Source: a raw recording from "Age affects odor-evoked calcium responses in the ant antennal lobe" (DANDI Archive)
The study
The authors image the antennal lobe of living clonal raider ants (Ooceraea biroi) of about two weeks (nurse-like) or two months (forager-like), giving five general odorants, two alarm pheromones or paraffin oil solvent, to ask whether odour coding differs with age.

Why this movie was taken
It is one of many recordings in that comparison, not chosen for what it shows. A 61-day-old worker received 48% 3-hexanone, a general odorant, triggered from 2.4 to 7.4 s. GCaMP6s (brighter when calcium rises) is in Orco-positive olfactory sensory neurons, whose axons end in the glomeruli. Two-photon imaging of the right antennal lobe; up is lateral, right is anterior, though the picture may be rotated or mirrored. Top row: mean of 4 planes 25-70 µm deep; bottom: 4 planes 85-130 µm. Left: fluorescence, contrast set separately per row. Right: dF/F against the first 3 volumes (dark grey no change, brighter a rise, black a fall). 40 volumes, 1.21 s apart, 0 to 47.18 s; 0.385 µm per pixel. Only 8 of 33 planes are used, so other glomeruli are missed. Planes are aligned in x and y only; depth shifts can cause flicker or mottling, and bleaching can cause slow dimming.

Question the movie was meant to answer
Does calcium in the sensory axons change around the odour, and if so where, when and in which direction?

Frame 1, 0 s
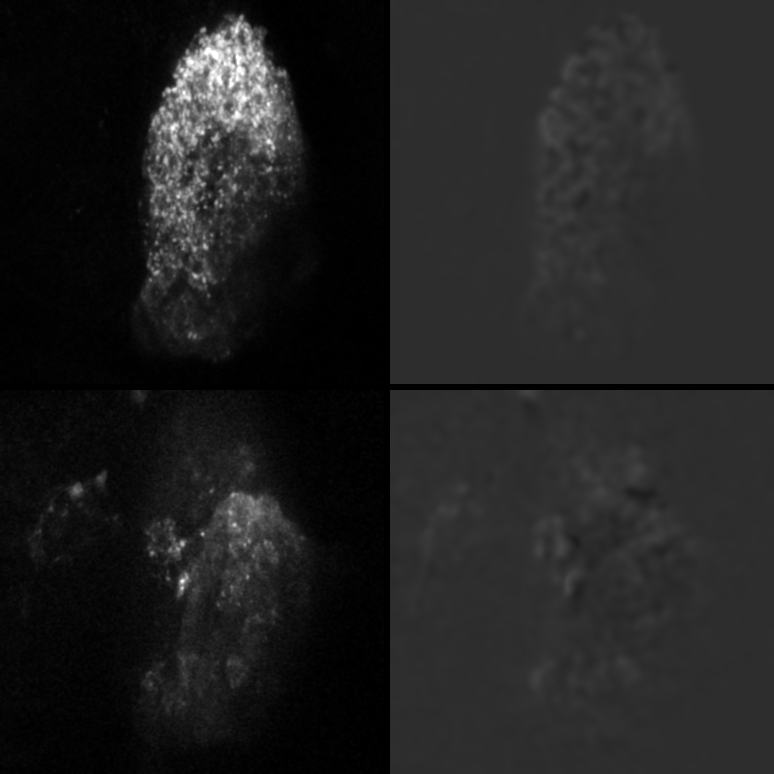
The Orco-positive olfactory sensory neurons of this old, forager-like ant send their axons from the antenna into the antennal lobe, where they end in glomeruli. In insects generally, neurons sharing a receptor converge on the same glomerulus, so an odour becomes a spatial pattern of active glomeruli, read by projection neurons and shaped by local inhibitory interneurons. Odorant opens receptor–Orco channels in the antenna; spikes then travel down the axons and open calcium channels in the terminals, which drives transmitter release. GCaMP6s reports that calcium, with a lag and slow decay. Because only sensory axons carry it, the signal is the lobe's input, not its output. The experiment asks which terminals respond to 3-hexanone.

At 0 s the axons are at rest, before the odour trigger. Their terminals pack the superficial lobe as dense bright puncta, probably varicosities; deeper, labelling is sparser, with small clusters beside a broad, dim neuropil. This resting brightness mixes sensor amount, axon density and baseline calcium, so it does not rank activity. The dF/F is nearly flat, as expected for a volume within its own baseline; the weak paired light and dark edges around the deep clusters fit slight tissue movement better than firing.

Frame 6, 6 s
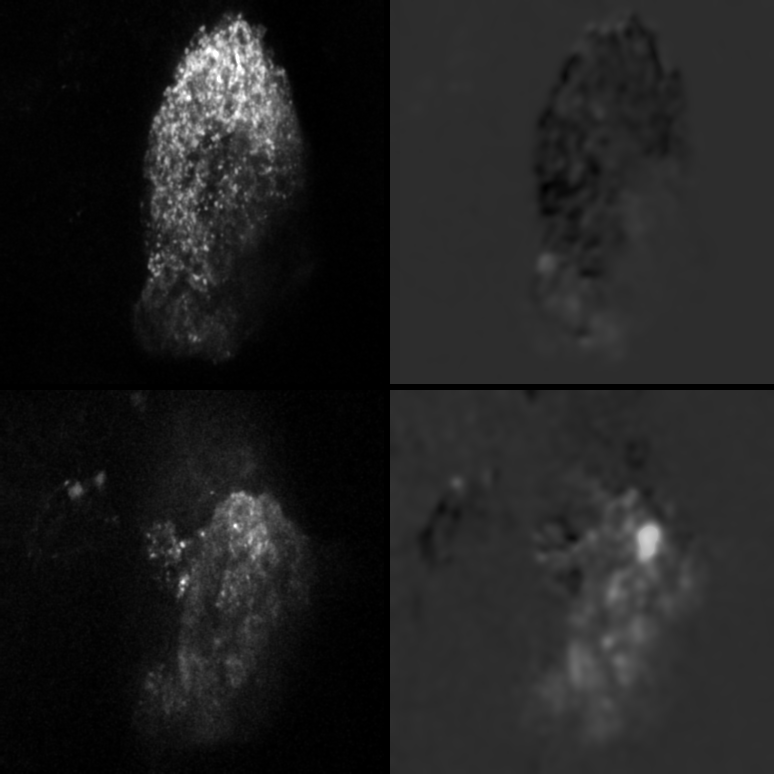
The sensory axons have begun answering 3-hexanone, and the input is concentrated in the deep lobe. Its terminals stay near baseline through about 4 s. At 5 s calcium rises, by about 45%, in one compact, glomerulus-sized spot near the upper (nominally lateral) end of the deep neuropil, and by 6 s that rise has doubled. A second, much weaker spot midway along the deep neuropil also starts at 5 s. The first rise falls 1.2 to 2.4 s after the trigger, a lag that probably combines odour delivery with sensor rise time.

By 6 s a weaker, patchy rise fills much of the neuropil toward the opposite end, and a small spot appears at that end of the superficial lobe. Probably the neurons converging on the strong spot carry a receptor well matched to the ketone, while this concentrated odour also drives others less. Scattered light or a depth shift could add to the diffuse part, but hardly explains focal spots growing in place.

Most superficial terminals dim instead, but this began before the trigger, so bleaching or movement explains it better than odour-driven inhibition.

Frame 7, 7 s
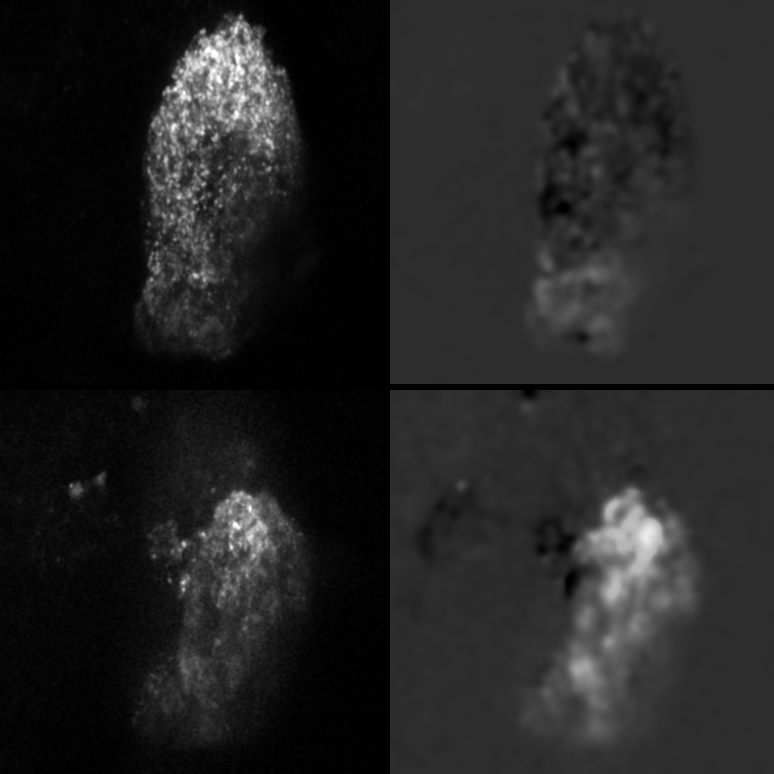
The sensory input is widening from one dominant spot to a group of neighbouring terminals while 3-hexanone is still being delivered. Within one volume, calcium rises strongly beside the first spot, in a ring-like patch and a band reaching toward the small clusters. The first spot keeps climbing too, from about 100% to 160% above baseline, at least as large a step as any neighbour's; bright rises are compressed in this display, which makes its gain look small. Its neurons are therefore still far from saturated. Patches farther along the deep neuropil also strengthen, and terminals at the nominally medial end of the superficial lobe now rise together.

Probably odour building up at the antenna is recruiting neurons with less sensitive receptors, though slower spiking or sensor lag could also stagger the onsets. The ring may be a glomerulus with axon endings around its rim, as in many insects.

The small clusters darken and the other superficial terminals turn mottled in the same volume, which fits a depth shift; that might distort some patches but hardly explains coordinated rises in both depth ranges. Most other superficial terminals still show no rise.

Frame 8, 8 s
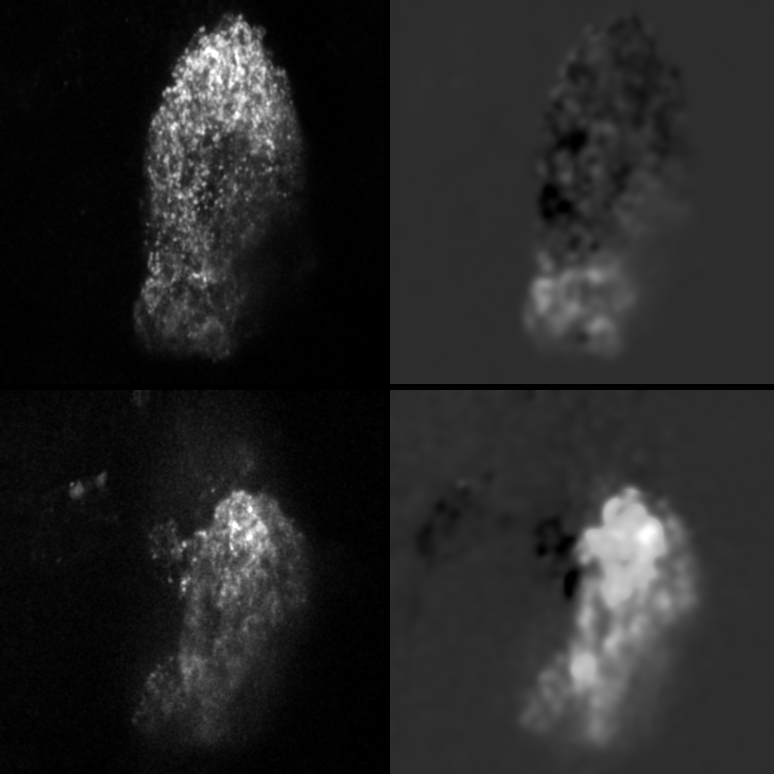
The sensory axons keep gaining calcium although the odour trigger ended at 7.4 s, within this interval. Odorant lingering in the air line or at the antenna probably keeps the neurons firing, and GCaMP6s lag adds to the delay; the frames cannot separate the two.

The first spot and its neighbours climb together. The spot passes 200% above baseline, a step as large as most of its neighbours', while the band beside it rises from about 75% to 125%, so the best-driven terminals show no sign of a plateau. The neighbours reach similar levels and merge into one broad active territory, which probably spans several glomeruli, since each patch strengthened in place; averaging across depths blurs their borders. The ring's centre has partly filled, weakening my rim-only reading.

Toward the nominally medial end, one deep spot sharpens into a second compact focus, and superficial terminals there strengthen too. A faint rise appears along one superficial flank, perhaps light scattered from deeper terminals. Most other superficial terminals remain at or below baseline, so the input is broad but still selective.

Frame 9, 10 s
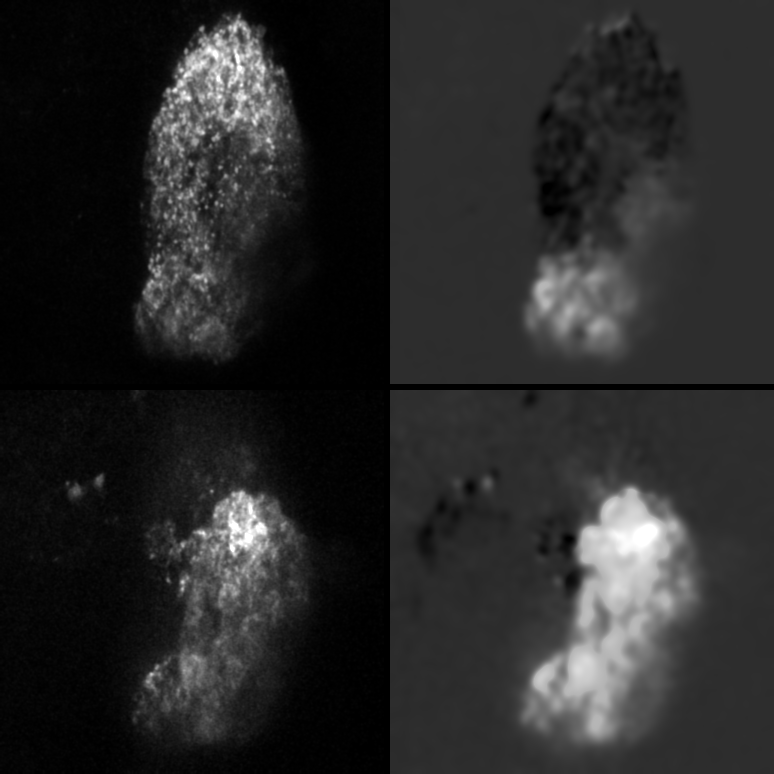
The sensory axons are still gaining calcium about 2 s after the trigger ended. Sensor lag alone now seems a weaker explanation, so lingering odorant or firing that outlasts it probably continues to load the terminals. In Drosophila, strong odour pulses can keep receptor neurons firing after the pulse (PMC4994068). The first spot climbs further, to about 270% above baseline, and its bright area widens as the band beside it catches up.

The fastest proportional gain is now toward the nominally medial end of the deep neuropil. There, the second focus expands and a neighbouring rounded patch, only about 55% up at 8 s, reaches about 200%, strongest along its rim and visible in raw fluorescence too. It is probably another glomerulus joining late, through less sensitive or slower receptor neurons. The lobe also shifts slightly in depth within this volume, as the superficial mottling clears, so part of the jump may be sampling; but at 6 s, with the superficial pattern much as now, the patch was barely raised. Superficial terminals at that end also strengthen.

Most other superficial terminals dim slightly further. Given the movement, this cannot be read as inhibition, though odour-related suppression is not excluded.

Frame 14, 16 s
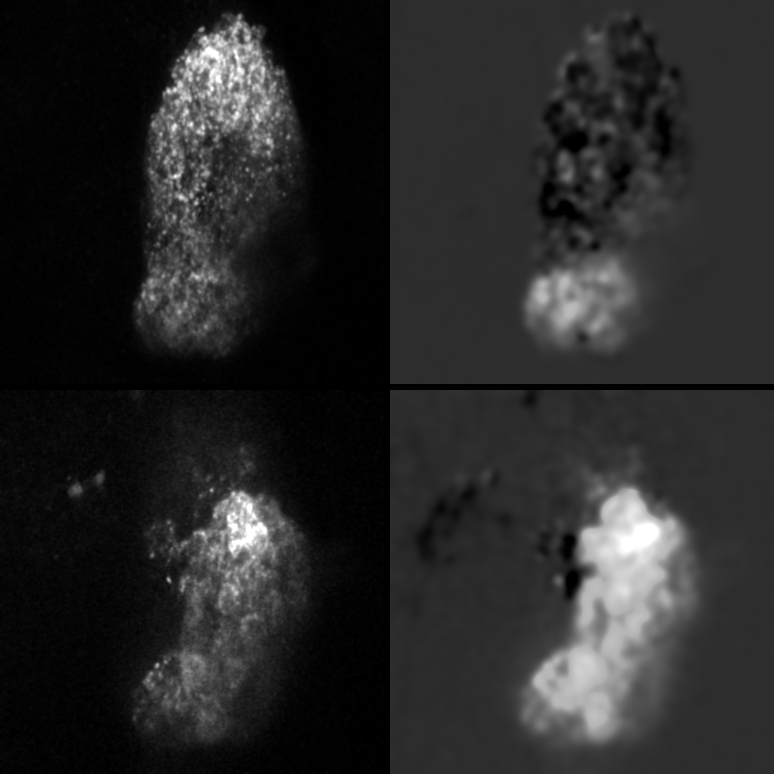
The sensory axons have reached a plateau and are only beginning to decline, with the deep territory still strongly loaded with calcium more than 8 s after the trigger ended. Most terminals hold or gain through about 12 s, when the first focus peaks near 290% above baseline; by 16 s the middle of the deep territory is about a tenth lower, the medial patches have changed little, and the superficial medial group keeps most of its rise. GCaMP6s decay alone would probably have removed more signal by now, so lingering odorant, prolonged receptor firing or slow calcium clearance probably sustains it. In Drosophila too, calcium in Orco axons can outlast the odour (PMC5960692).

Between 12 and 13 s the antennal lobe probably shifts in depth, back to the state it had at 7 to 8 s: the superficial puncta change pattern abruptly in raw fluorescence, and their dF/F turns into mixed light and dark patches that last to 16 s. In the same step the spot midway along the deep neuropil, active since 5 s, resolves into a small C-shaped rim, probably one glomerulus. The faint puncta beyond the first focus may be differently sampled axons. The superficial flank's weak rise also fades, but the shift prevents reading it as a faster recovery.

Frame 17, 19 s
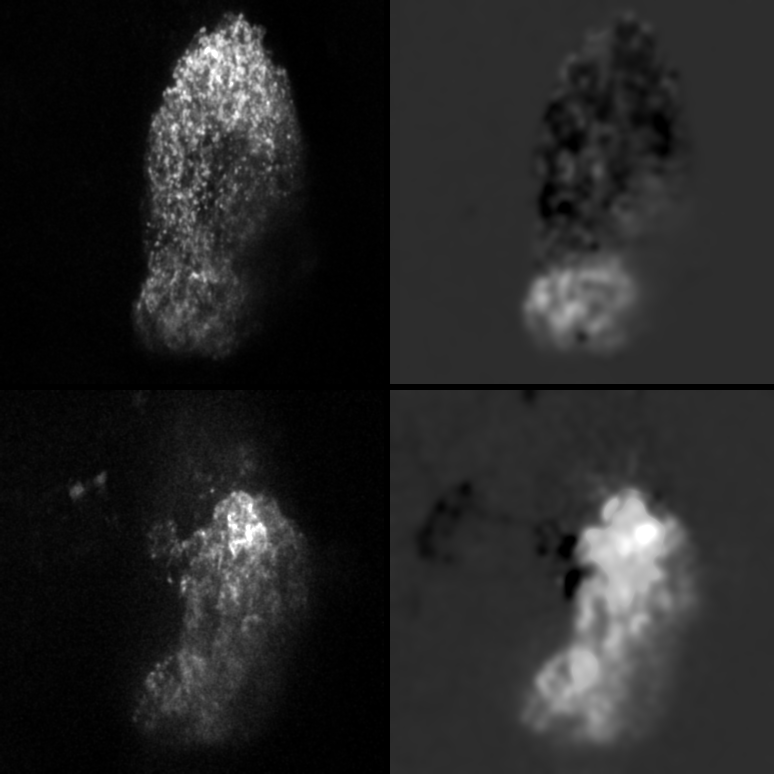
The sensory axons are now clearing calcium, unevenly. Between 16 and 19 s the deep middle and medial terminals dim steadily, separating the merged territory into patches again, and the superficial medial group weakens too. The ring-like group beside the first focus loses about 30% of its rise, twice the focus's own proportional loss, so closeness to the focus does not protect terminals. The first focus contracts to a compact core that remains strongest, while one rounded medial patch outlasts its neighbours. Probably the remaining odorant is falling below what the less sensitive receptor neurons need, leaving the best-matched ones driven longest; differences in calcium extrusion or receptor deactivation could give the same order.

At 17 and 18 s the superficial terminals return to a more even dimness, and mottling resumes at 19 s, so the lobe is probably moving back and forth in depth. The superficial flank's weak rise reappears when the mottling clears, so its earlier loss was not recovery. The smooth dimming still fits bleaching, though weak suppression remains possible. The medial hollow persists throughout, so it may be real glomerular structure.

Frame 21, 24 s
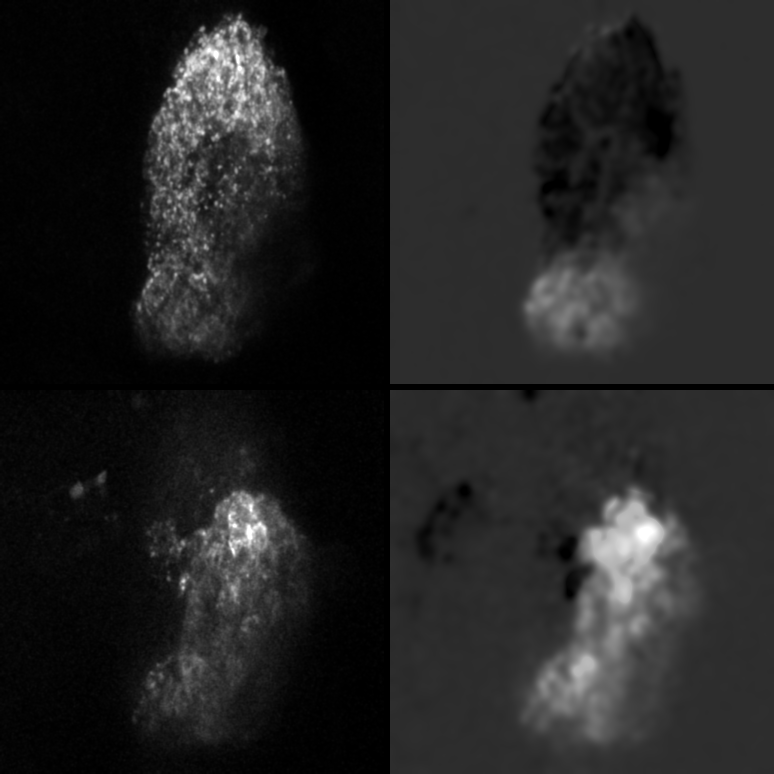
The sensory axons keep clearing calcium slowly, and the input is narrowing toward the first focus. From 19 to 24 s the deep middle and medial terminals and the superficial medial group lose signal gradually, while the focus keeps a bright core. Nearly 17 s after the trigger ended, the band beside it also remains well above baseline, but the ring-like group has already lost over half of its peak rise. This slow, graded decline still fits lingering odorant driving the best-matched receptor neurons longest, but a larger initial calcium load or slower extrusion in those terminals would look similar.

Some of the sharper changes are probably movement in depth. The faint puncta beyond the first focus are clear from 21 to 23 s and vanish at 24 s, just as the superficial mottling largely gives way to more even dimness. The rounded medial patch shrinks and its neighbouring hollow becomes less distinct in the same step, which weakens my reading of that hollow as real glomerular structure. The superficial flank's weak rise persists but is fading, and no new glomerulus clearly joins.

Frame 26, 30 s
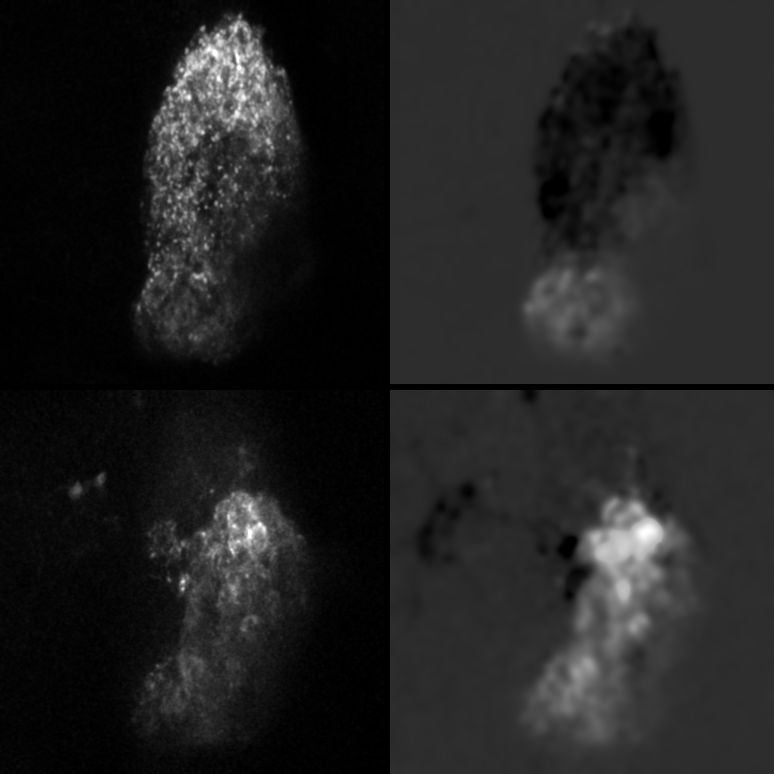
The sensory axons are still clearing calcium slowly, with no renewed activity and no new glomerulus clearly joining. The medial terminals lose the most: from about 28 s the compact spot in the deep medial group fades into its surroundings, and the superficial medial group dims gradually, losing about a third of its remaining rise while keeping its shape. The first focus loses only about 15% and the band beside it about 20%, and they stay strongest almost 23 s after the trigger ended. The ring-like group, though just as close, is down to about a third of its peak. The C-shaped spot midway along the deep neuropil holds steady.

This graded contraction still fits lingering odorant driving the better-matched receptor neurons longest, but larger calcium loads or slower extrusion there remain possible. Bleaching may add to the overall decline, though it would not readily explain the regional difference.

The faint puncta beyond the first focus return at 27 s, disappear, and return at 30 s, alongside changes in superficial mottling, so they probably reflect movement in depth rather than repeated firing. The remaining superficial terminals stay below baseline, giving no clear evidence of odour-driven suppression.

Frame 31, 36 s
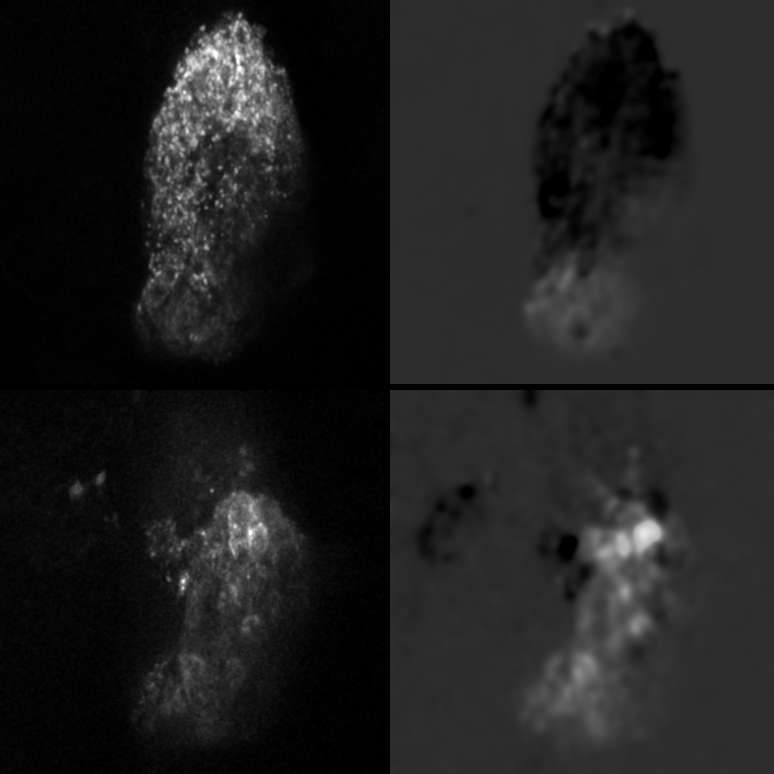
The sensory input is contracting onto the first focus, which itself now clears faster than before. Its core falls from about 175% to 120% above baseline, while the band beside it loses over 40% of its remaining rise and thins into separate patches. The ring-like group, which has been losing calcium since 16 s, is almost back to baseline. The deep medial and superficial medial terminals also dim slowly, without clear renewed activity. The C-shaped spot midway along the deep neuropil changes little, so almost 29 s after the trigger ended two small sites hold calcium best.

The order still fits residual odorant falling below what most receptor neurons need while the best-matched ones keep firing; slower calcium extrusion in those terminals would look the same. Part of the loss is probably a depth shift: at 31 s the focus, ring and band all drop within one volume, dark spots deepen at the focus's edge, and the faint puncta beyond it vanish and return by 35 s. Other superficial terminals darken unevenly, so bleaching plus movement remains likelier than odour-driven suppression.

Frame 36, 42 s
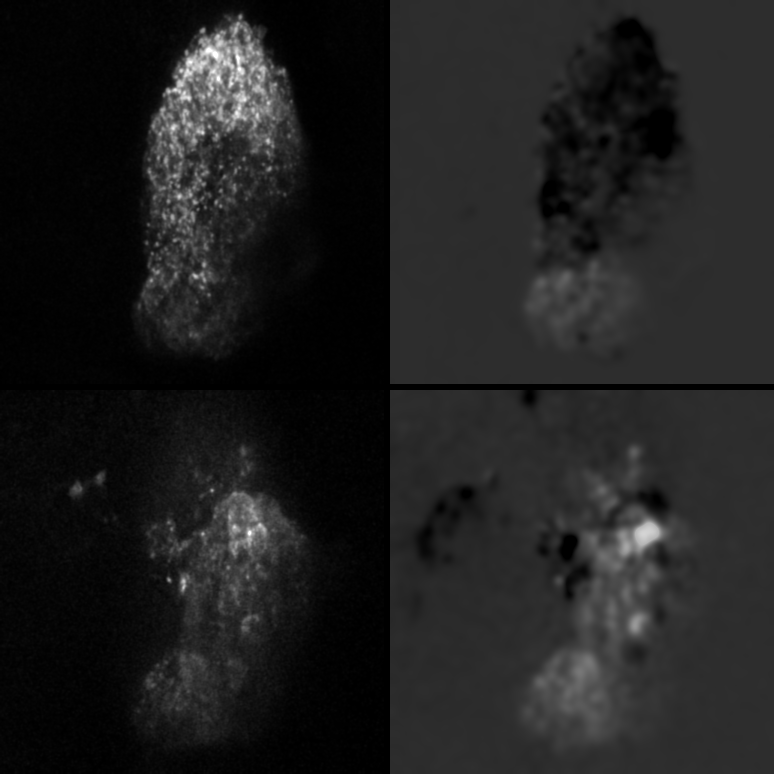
Clearance has almost stalled in the first focus, which remains the strongest input almost 35 s after the trigger ended. Its core steps down at 38 s and then holds near 95% above baseline, about a third of its peak, while the C-shaped spot midway along the deep neuropil flickers around a level it has kept for over 10 s. Elsewhere decay continues weakly: the middle of the deep neuropil thins, the brighter spot in the deep medial group blends into a weak, even, rounded territory, and the superficial medial terminals dim slightly. A held level in two small sites suggests continued firing there, from residual odorant or the neurons' own activity, balancing clearance; very slow extrusion is also possible.

The change in the neighbouring band is less certain. It weakens at 39 s, partly returns by 41 s and weakens again at 42 s, while the puncta beyond the focus become clearer at 39 and 42 s. Such opposite swings suggest the lobe moving through the sampled depths, and the focus's step at 38 s may share that cause.

Some superficial terminals return toward baseline in patches. Irreversible bleaching alone cannot explain that; movement probably contributes, though recovery from weak suppression is not excluded.

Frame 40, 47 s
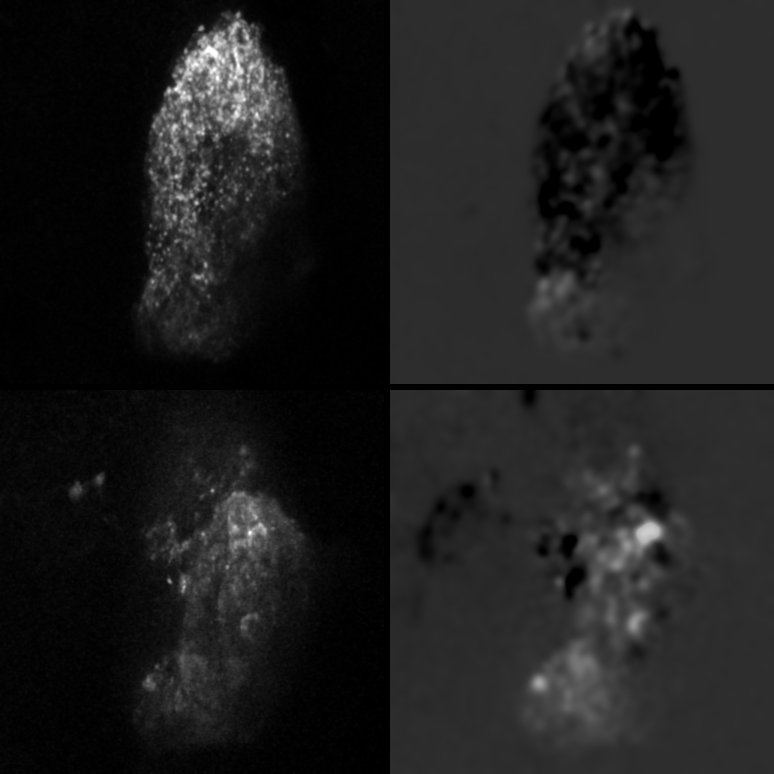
The sensory axons still hold calcium in the deep lobe almost 40 s after the trigger ended, and a compact spot at the edge of the deep medial group is now brightening against this slow clearance. It climbs from about 60% at 42 s to about 135% above baseline at 47 s, in raw fluorescence too. The spot lies in the rounded patch that joined late, at 10 s, so the axons there had already responded once. Its ups and downs partly follow the puncta beyond the first focus, so depth movement modulates it; yet it stays bright when the puncta fall at 46 and 47 s. Superficial terminals in line with it also keep their calcium while the rest of the superficial medial group nears baseline. This could be late firing in a few axons, but bright varicosities drifting into the sampled planes remain possible.

The first focus remains strongest, with patchy neighbours, and declines only slightly; the C-shaped spot midway along the deep neuropil holds. The superficial medial group fades, partly returns at 45 s and fades again, so movement contributes alongside clearance. The recording ends before baseline returns: the input after the odour is a selective, long-lasting calcium rise, without convincing suppression.

